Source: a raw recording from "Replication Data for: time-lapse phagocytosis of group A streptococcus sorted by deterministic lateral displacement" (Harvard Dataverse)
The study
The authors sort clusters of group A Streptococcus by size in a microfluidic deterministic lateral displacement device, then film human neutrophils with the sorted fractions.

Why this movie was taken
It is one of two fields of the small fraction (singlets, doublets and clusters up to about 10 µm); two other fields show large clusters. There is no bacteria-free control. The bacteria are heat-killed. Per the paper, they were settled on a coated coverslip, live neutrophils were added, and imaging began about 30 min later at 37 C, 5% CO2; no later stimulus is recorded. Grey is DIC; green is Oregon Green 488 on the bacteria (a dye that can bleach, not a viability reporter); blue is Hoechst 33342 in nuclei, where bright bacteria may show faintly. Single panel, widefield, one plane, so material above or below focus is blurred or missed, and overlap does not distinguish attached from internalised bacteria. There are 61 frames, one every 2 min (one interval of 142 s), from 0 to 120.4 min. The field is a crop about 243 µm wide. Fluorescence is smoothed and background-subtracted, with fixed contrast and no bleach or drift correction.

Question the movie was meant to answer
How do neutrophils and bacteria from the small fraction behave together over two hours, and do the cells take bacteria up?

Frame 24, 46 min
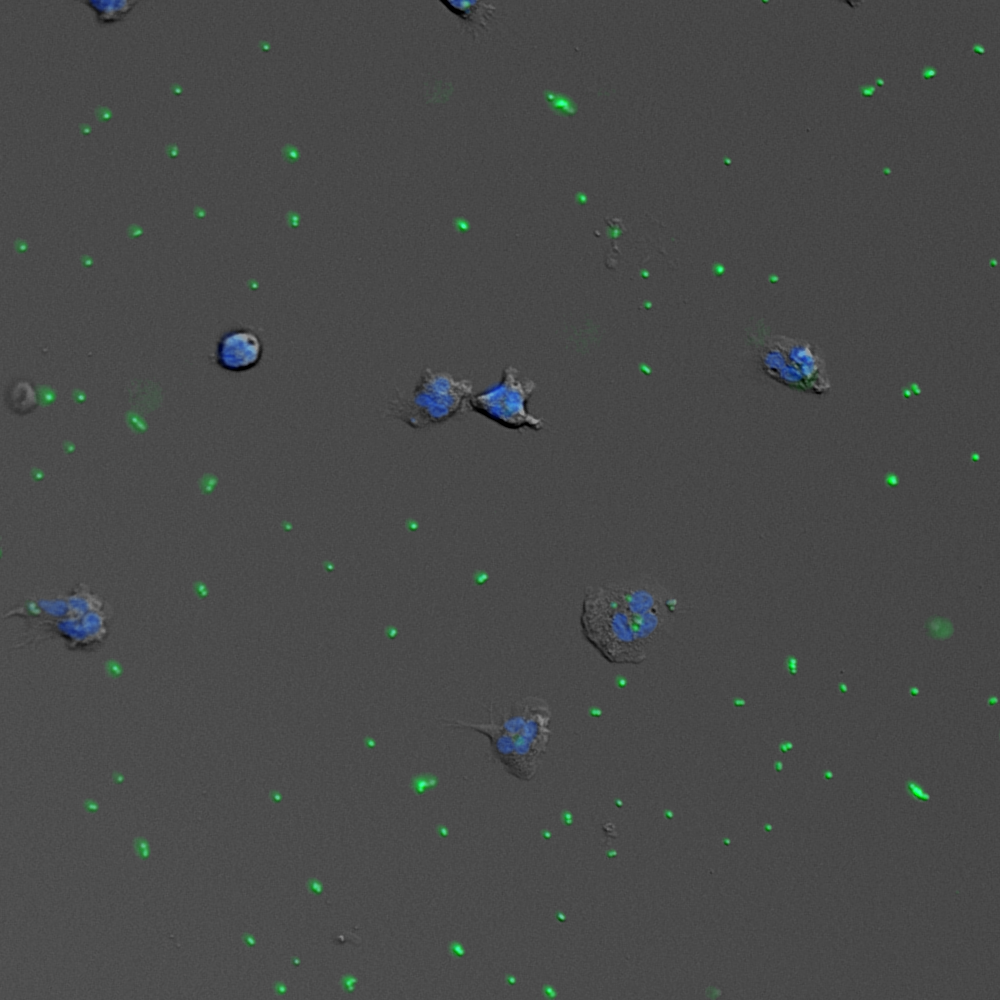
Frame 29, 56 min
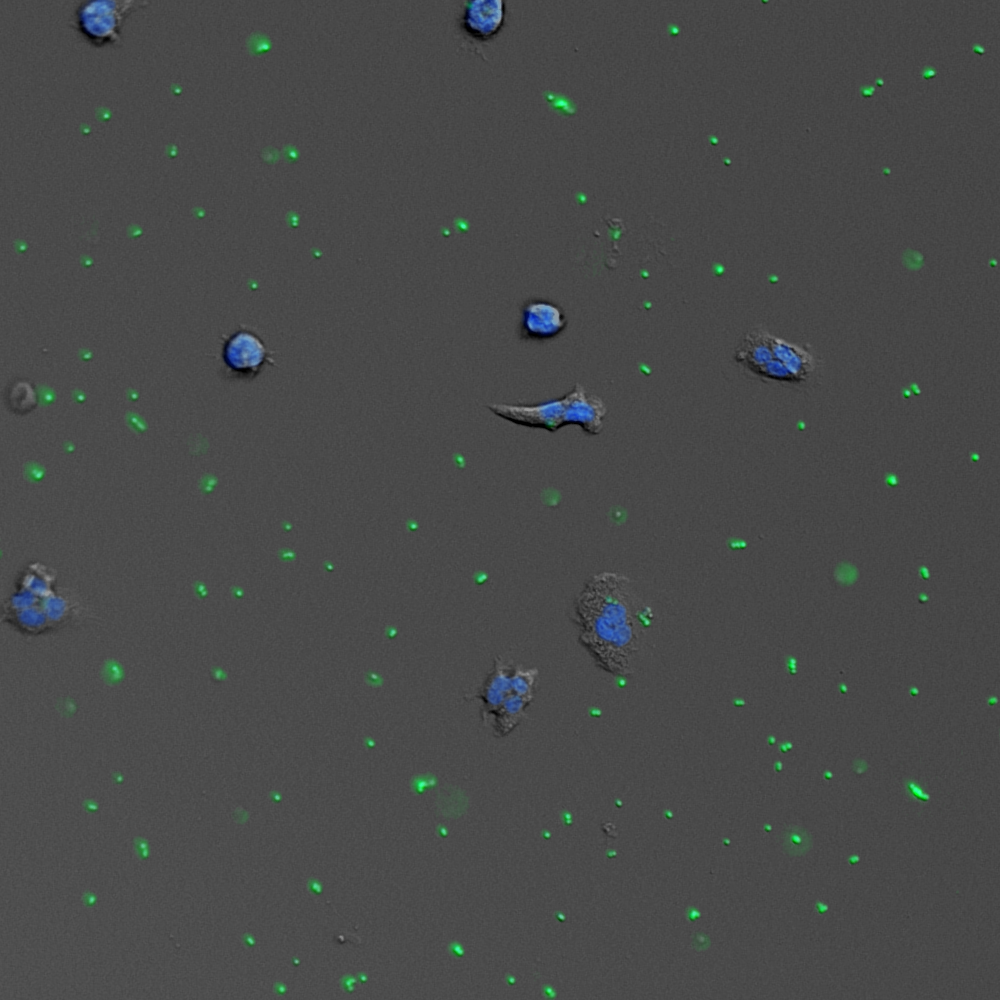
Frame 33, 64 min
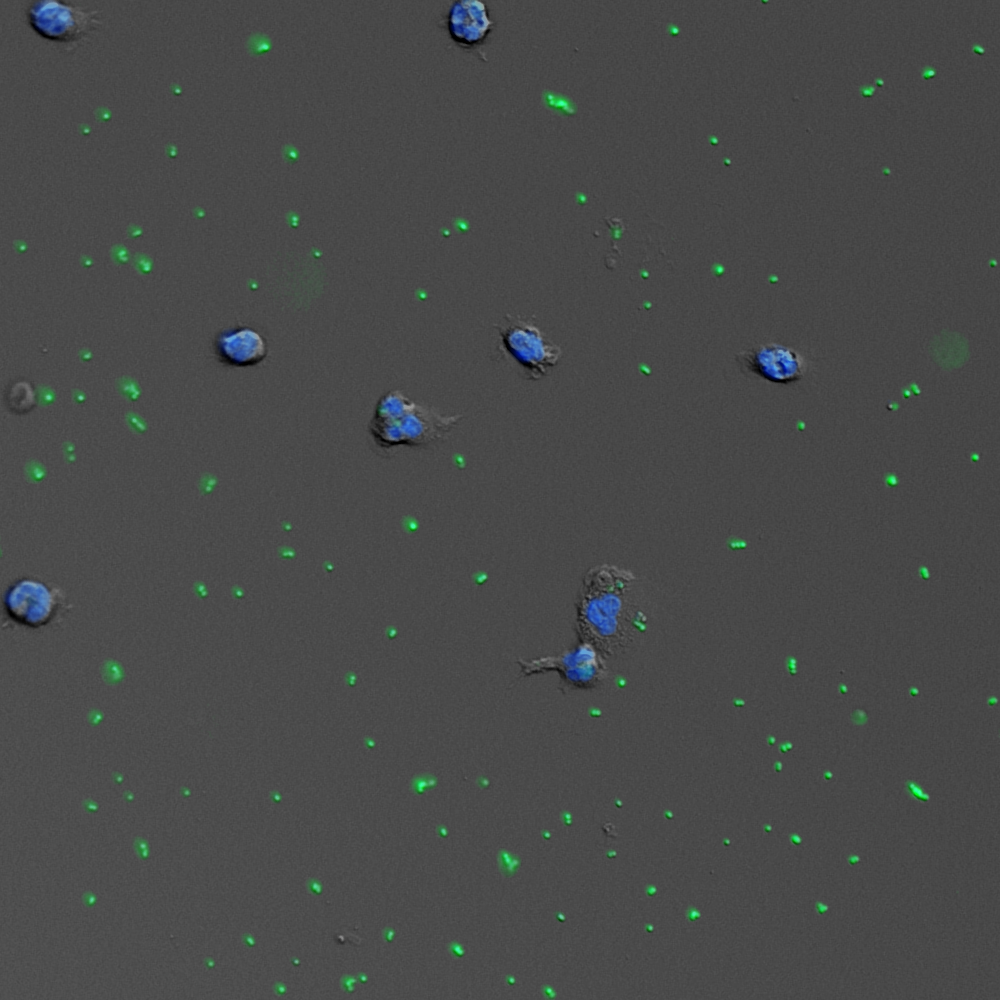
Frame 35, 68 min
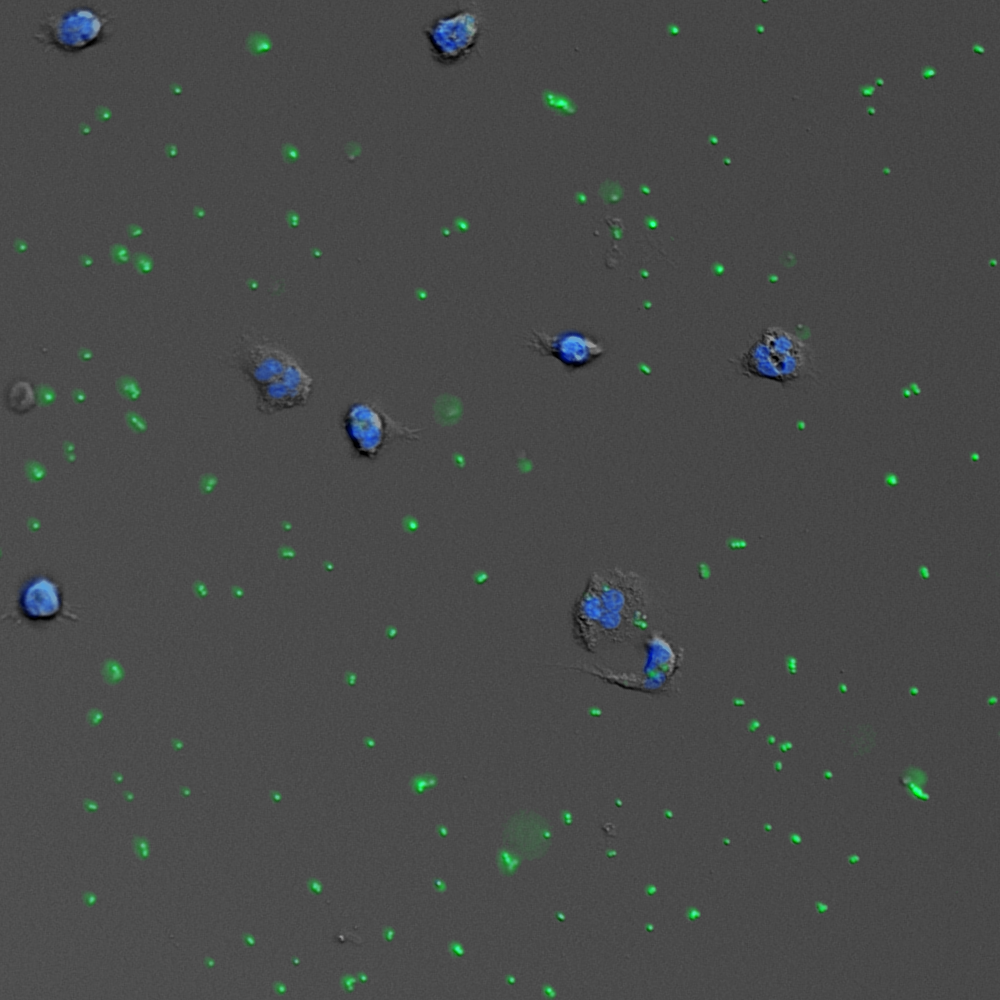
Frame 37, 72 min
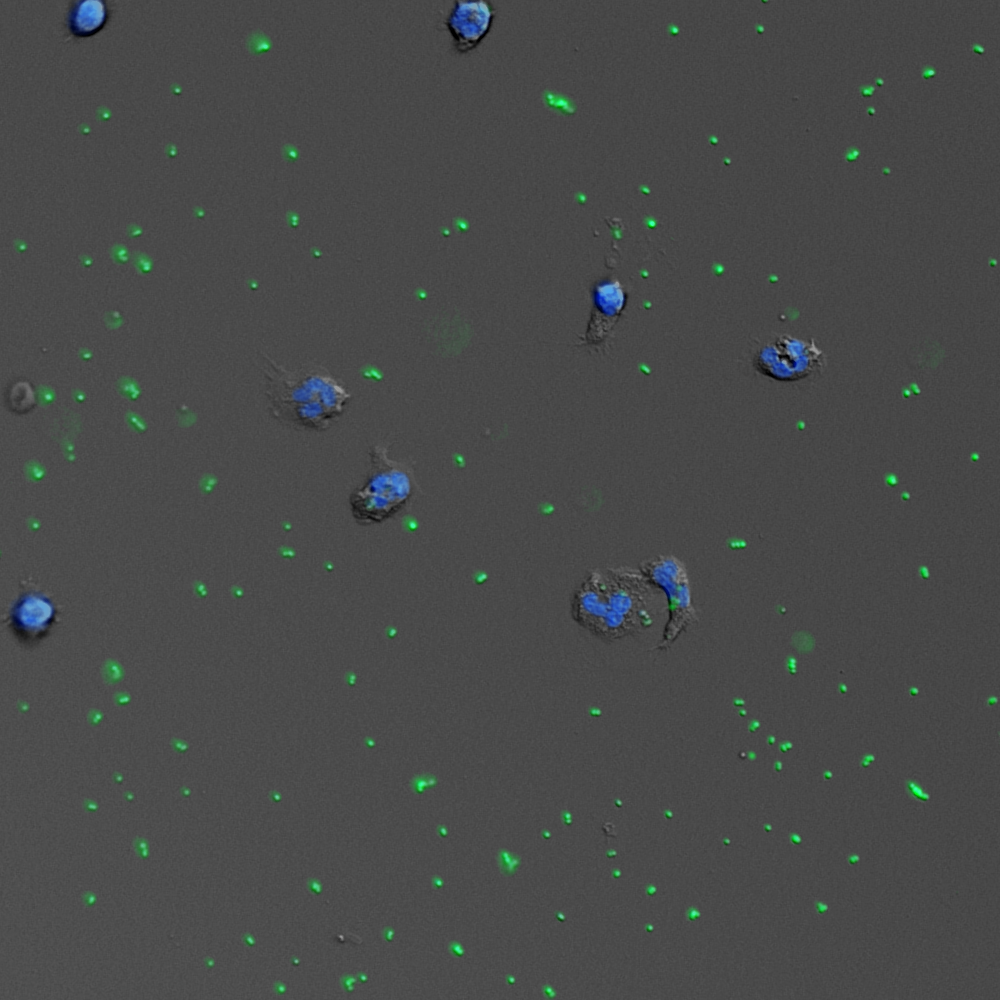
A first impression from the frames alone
Marginal cargo stays fixed to the glass while the cell slides off it and later back over it. Seen, judged by eye against settled bacteria: from about 48 to 84 min the marginal cluster keeps nearly the same place on the coverslip, while the nucleus first moves away from it and then returns beside it. This suggests a simpler reading than note 6: the cell may have moved off anchored cargo, with no active transport to the margin. Inference: previously mobile cargo became fixed to the substrate, by expulsion and sticking or because it was always beneath the cell. It would explain why a neighbour could take it. The remaining dim granules later lie close to the nucleus without having been engulfed anew.

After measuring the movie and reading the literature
Bacteria at a neutrophil's edge creep, not anchored
In one spread neutrophil, the nucleus moved away from a small clump of bacteria at the cell's edge and came back, while the clump moved less than the nucleus but crept about two micrometres, so it was not rigidly stuck to the glass; whether it was inside, on or under the cell could not be tested.

This is one clump in one neutrophil, and the test that would place it inside, outside or beneath the cell could not be run on single-plane widefield images.

A neutrophil that had collected heat-killed streptococci spread out and nearly stopped at about 50 min, with a small clump of bacteria at its right margin. The first reader proposed that the clump was anchored to the coverslip and that the cell slid off it and later back over it.

The relative motion is real (1 of 1). The gap between clump and nuclear edge widens from 3.5 to 6.1 um by frame 32 and closes to 1.9 um by frame 43; the nucleus travels about three times further net than the clump.

The anchoring is contradicted. After drift correction the bright part creeps 10.8 px (2.6 um) from frame 27 to 34 and is 8.6 px from its start at frame 35. Over the same interval 68 settled bacteria move a median of 0.11 px, at most 1.4, and a bacterium on the glass at this cell's own margin stays within 0.1 px. At 42-50 min the dim part of the clump was still carried behind the moving cell and the bright part lay over or beside the nucleus. Against this reading, creep is uneven: only 2.2 px start to end in frames 29-37.

Nor is it shown that the cell left the clump. Weak DIC texture persists beside it, but at frames 30-33 it is close to background, and the automatic outline contains the clump itself.

The simplest account is cargo lodged in or on a thin margin while the nucleus and cell body shift. In the second small-fraction movie one spread cell behaves similarly, nucleus 29 px and rear granules 17.5 px. An automatic sweep there found 6 windows from perhaps three cells, unchecked by eye: none held static cargo, and in two the cargo moved as far as the nucleus or farther.

The clump also changes: at frames 36-37 a neighbour touches it and most bright signal leaves. Uptake by the neighbour is plausible but unmeasured, and needs no prior anchoring.

Projection or averaging did not make this: frames are single planes, complete in time, smoothed by only 1 px. But one plane hides height, and fixed gamma contrast limits intensity comparison.

Nearest in print are bacteria carried at the neutrophil rear (PMC3174955) and neutrophil-to-neutrophil transfer by drop-off (PMC6746390). The record does not mention this; the source paper could not be found to read. What is new is one ordinary example.

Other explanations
1. Rigidly anchored to the coverslip (the reader's view), about 5%. For: moves less than the nucleus, 2.2 px net in f29-37. Against: the settled-bacteria ruler and margin control, and carriage by the cell before f26.
2. Expelled or always external, loosely stuck to glass and/or rear membrane and dragged, about 25%. For: extreme margin, weak lamella texture at f30-33, a neighbour apparently takes the bright part at f36-37. Against: texture clear around the remainder later, and it stays near the nucleus afterwards. Only an outside stain separates this from the best explanation.
3. Drift, focus or centroid artefact, under 5%. Drift was subtracted and the bright peak alone moves; the f36-37 jump is a change of composition.
4. Active transport through the cytoplasm: not separable at 2 min intervals and not required.

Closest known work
Nearest: PMC3174955 (passages opened): live imaging of human neutrophils on glass with Neisseria carried on the uropod, reversibly attached, sometimes internalised there. Same: bacteria kept at the rear margin. Differs: live piliated bacteria, pilus-dependent, polarised moving cells.
PMC6746390 (passages opened): neutrophil-to-macrophage shuttling; S5A Fig also shows neutrophil-to-neutrophil transfer by drop-off, donor departure and reuptake. Same: the route the reader suggests. Differs: fungal conidia, zebrafish, donor leaves; here the donor stays and drop-off is not shown.
PMC5496873 (passages opened): human neutrophils with Acinetobacter; returned passages do not report this.
PMC7480536 (abstract only): dendritic cells expel phagocytosed bacteria.
Left as new: only one example of heat-killed streptococcal cargo creeping at a spread cell's margin while the nucleus leaves and returns.

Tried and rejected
Whole-field registration: replaced by settled-bacteria tracks, as uptake and arrivals change the field. First outline script failed and was rewritten. Cluster-nucleus step correlations (0.67/0.36 in f27-35; 0.41/0.62 in f37-43) are positive, which would favour some co-movement, but rest on 6-8 steps and were not used. Automatic right margin: circular. Neighbour green totals: the cell crosses the box, so they do not test transfer. First sweep missed the known event because its distance limit was too short; the second recovers it but drops windows with zero median step, so it cannot itself rule out static cargo. Centroids after f46 mix granules and were used loosely.

